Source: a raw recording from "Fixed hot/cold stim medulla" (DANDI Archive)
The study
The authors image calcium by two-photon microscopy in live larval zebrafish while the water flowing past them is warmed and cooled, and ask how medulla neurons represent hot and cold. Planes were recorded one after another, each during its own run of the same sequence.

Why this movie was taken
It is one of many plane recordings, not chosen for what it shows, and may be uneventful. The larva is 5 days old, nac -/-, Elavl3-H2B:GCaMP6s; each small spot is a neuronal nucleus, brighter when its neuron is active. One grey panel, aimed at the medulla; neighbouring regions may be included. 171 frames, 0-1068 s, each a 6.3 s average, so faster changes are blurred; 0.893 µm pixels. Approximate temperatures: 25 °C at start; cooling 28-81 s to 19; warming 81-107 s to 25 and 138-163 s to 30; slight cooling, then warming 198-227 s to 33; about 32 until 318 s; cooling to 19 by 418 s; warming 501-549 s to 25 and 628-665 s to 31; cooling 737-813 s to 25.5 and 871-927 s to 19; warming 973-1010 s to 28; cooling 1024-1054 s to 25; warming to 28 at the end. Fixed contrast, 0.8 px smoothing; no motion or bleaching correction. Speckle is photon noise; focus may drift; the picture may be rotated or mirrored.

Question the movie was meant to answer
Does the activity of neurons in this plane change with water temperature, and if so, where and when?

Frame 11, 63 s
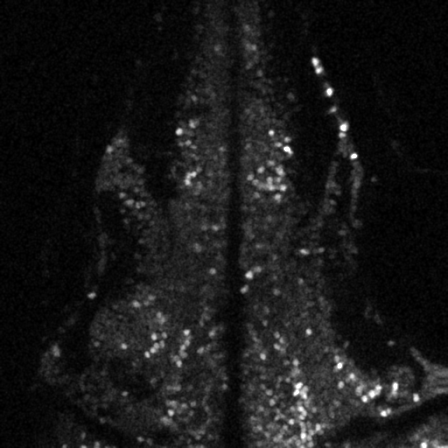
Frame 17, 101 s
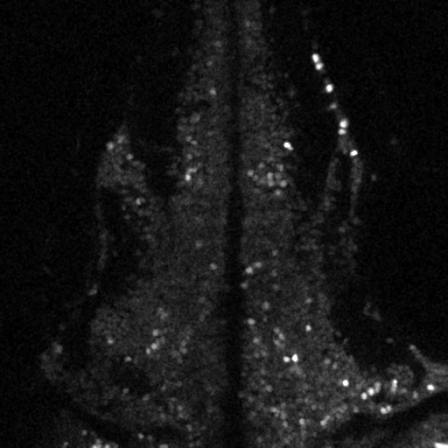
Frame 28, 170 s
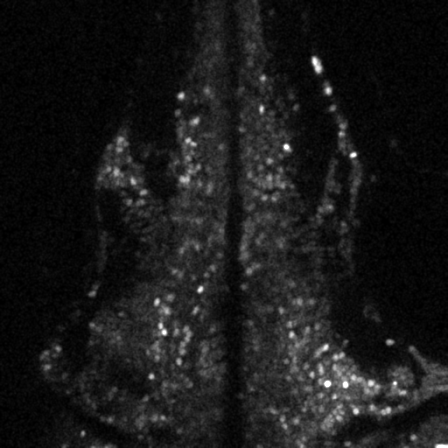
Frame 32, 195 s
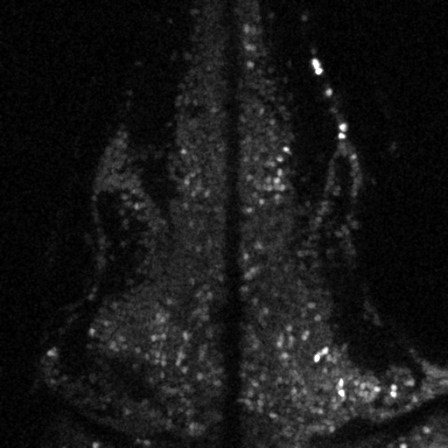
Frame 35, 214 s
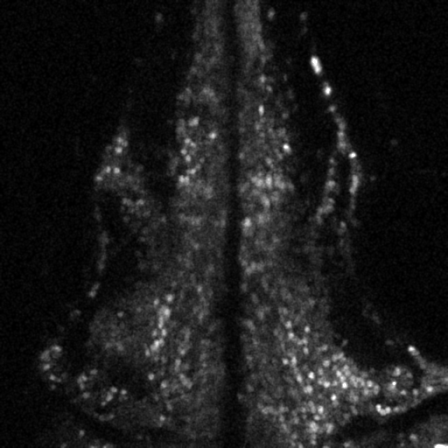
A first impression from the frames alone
A two-cell detector of falling temperature with slow, integrator-like kinetics. Seen: the pair is bright at 57-88, 352-427, 779-823 and 911-917 s, and faint or absent at 101-151, 452-515, 854-880 and 942-1068 s. It answers cooling in two different focal states, with chain shapes matching 63 s and 364 s. It is silent at 854-880 s in nearly the same plane where it was bright at 792-823 s, so focus drift is a poor explanation. Faint outlines remain at 270-302 s, so the cells can be located when quiet. It looks brightest late in the longest cooling (396 s). Inference: onset 15-35 s into a ramp and loss over tens of seconds, longer than the sensor decay cited in the notes, suggest leaky integration of the temperature fall rather than a fixed cold threshold. The short cooling to 25 °C at 1024-1054 s does not recruit it.

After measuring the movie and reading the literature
Hindbrain cells that respond to falling temperature
Two neighbouring neurons at the edge of a young zebrafish's hindbrain light up slowly in each of four long coolings and go quiet within about a minute when the water stays cold, but many other cells behave alike, so they are not a special two-cell detector.

At the lateral edge of the hindbrain two nuclei, 14.6 µm apart, brighten together (r=0.91) in four of four long coolings and go dark between them. Frames with similar surrounding structure show them bright and then dark (132 vs 137 and 149 vs 153, both r=0.86), so drift does not explain the main pattern. The first reader described this well, but missed a smaller response at 226-263 s that begins in hot water and accompanies a field-wide brightening; it may reflect movement or arousal, which was not recorded.

The cells do not report cold itself: both are bright at 19 °C as a ramp ends and nearly silent after 40-60 s of hold. Nor do they follow the momentary rate; a leaky sum of cooling with a 20-30 s memory fits better (R2 0.85-0.88 against about 0.6) and predicts the unused last 200 s better. The indicator is not the limit: the same nuclei lose signal with a 5-6 s time constant when the water warms, against 16-19 s when it is held at 19 °C. Averaging over 6.3 s cannot create that difference.

Does warming subtract, as a signed memory would require? The evidence is mixed. Loss is faster in warming in 540 of 587 testable cooling sites, and a signed model predicts held-out data better than a cooling-only sum in 473 of 677. But plane 9 favours the other model (signed better in 24/90), the pair barely distinguishes them, and the final cooling from 28 to 25 °C, silent in the pair, is not special in the population: at a matched 2.3 °C drop it is weaker than the 737 s ramp in 347 of 677 sites, which is chance. I therefore withdraw it as population evidence. Start temperature, history and order are confounded, and integration in these cells cannot be told from an adapting input.

The two-cell claim does not hold. In this plane 73 of 421 active sites pass the same fit, the pair ranking 2nd and 17th, although one of twelve time-shifted nulls reached 74. The profile exceeds every null in four of five other movies, including two other fish, but not in plane 14 (41/426; null maximum 191). No mirrored or repeated pair was found, with sparse sampling.

The record names hot and cold coding as its subject; its paper was not found. The nearest paper opened describes adapting, rate-tracking thermosensory neurons in flies, and insect cold cells inhibited by warming are established. What remains is an ordinary class of cell in a less studied place, with a signed-memory idea that needs paired coolings after warm and neutral periods.

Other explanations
Adapting cooling input with no central integration (about 0.5; compatible with the best explanation): cannot be separated here, needs afferent recordings.
Leaky sum of cooling only, warming ignored (about 0.3): nearly equal for the pair, preferred in 66/90 plane-9 sites; does not explain faster loss in warming (540/587), unless a sustained cold component in the hold is responsible.
Fixed cold threshold (<0.02 for the pair): rejected by 2/2 cells silent at 19 °C hold.
Instantaneous rate blurred by sensor (about 0.05): poor fits and slow hold decay.
Focus drift (<0.05 for the main pattern): matched bright/dark frames; but 4 image-structure components explain 63% of A's variance (these contain activity and focus), so drift may shape amplitudes.
Swimming or arousal (about 0.1): tail not recorded, so untested. Correlation of A with the field mean is only 0.18, but the 226-263 s events coincide with field-wide brightening.
Privileged two-cell detector (<0.05): 73/421 sites in the plane pass the same fit; the pair ranks 2nd and 17th.

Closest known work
Nearest opened: PMC10624821 (passages): Drosophila second-order thermosensory and lateral-horn neurons track rate of temperature change, not absolute temperature, with an adaptation model. Same: derivative-like, adapting. Differs: fly, fast ramps, responds to heating as well as cooling. What is left as new: cooling-selective cells with tens-of-seconds kinetics in larval zebrafish hindbrain, which the unseen source paper may already report.
PMC4843090 (opened, passages): review; insect cold receptors excited by cooling and inhibited by warming, with cold projection neurons. Same: warming opposes cooling. Differs: insects.
PMC10770330 (abstract only): C. elegans rapid-cooling avoidance.
Zebrafish heat-circuit work recalled from memory: the id tried (PMC5985529) was unavailable; nothing is claimed from it.
Searches cover only titles and abstracts of open papers.

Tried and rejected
Rejected: focus drift as the whole cause; fixed cold threshold and unleaky rate; uniqueness of the pair; mirrored pair (not found). Withdrawn after a check: my earlier counts of 26-70 matching sites per movie as evidence (a check had no null), and the claim that absence of a 1024-1054 s response is a population-wide sign of warming history (a check used equal time, not equal drop, and a template that predicts silence).
Could raw-data processing produce it? 6.3 s averaging and 0.8 px smoothing cannot make a 16-19 s tail in nuclei that also show 5-6 s; display clipping can compress peaks; no frame-level bouts can be seen. One movie per plane and one stimulus order. Not possible here: recorded exact temperature, tail motion, varied ramps, atlas registration.

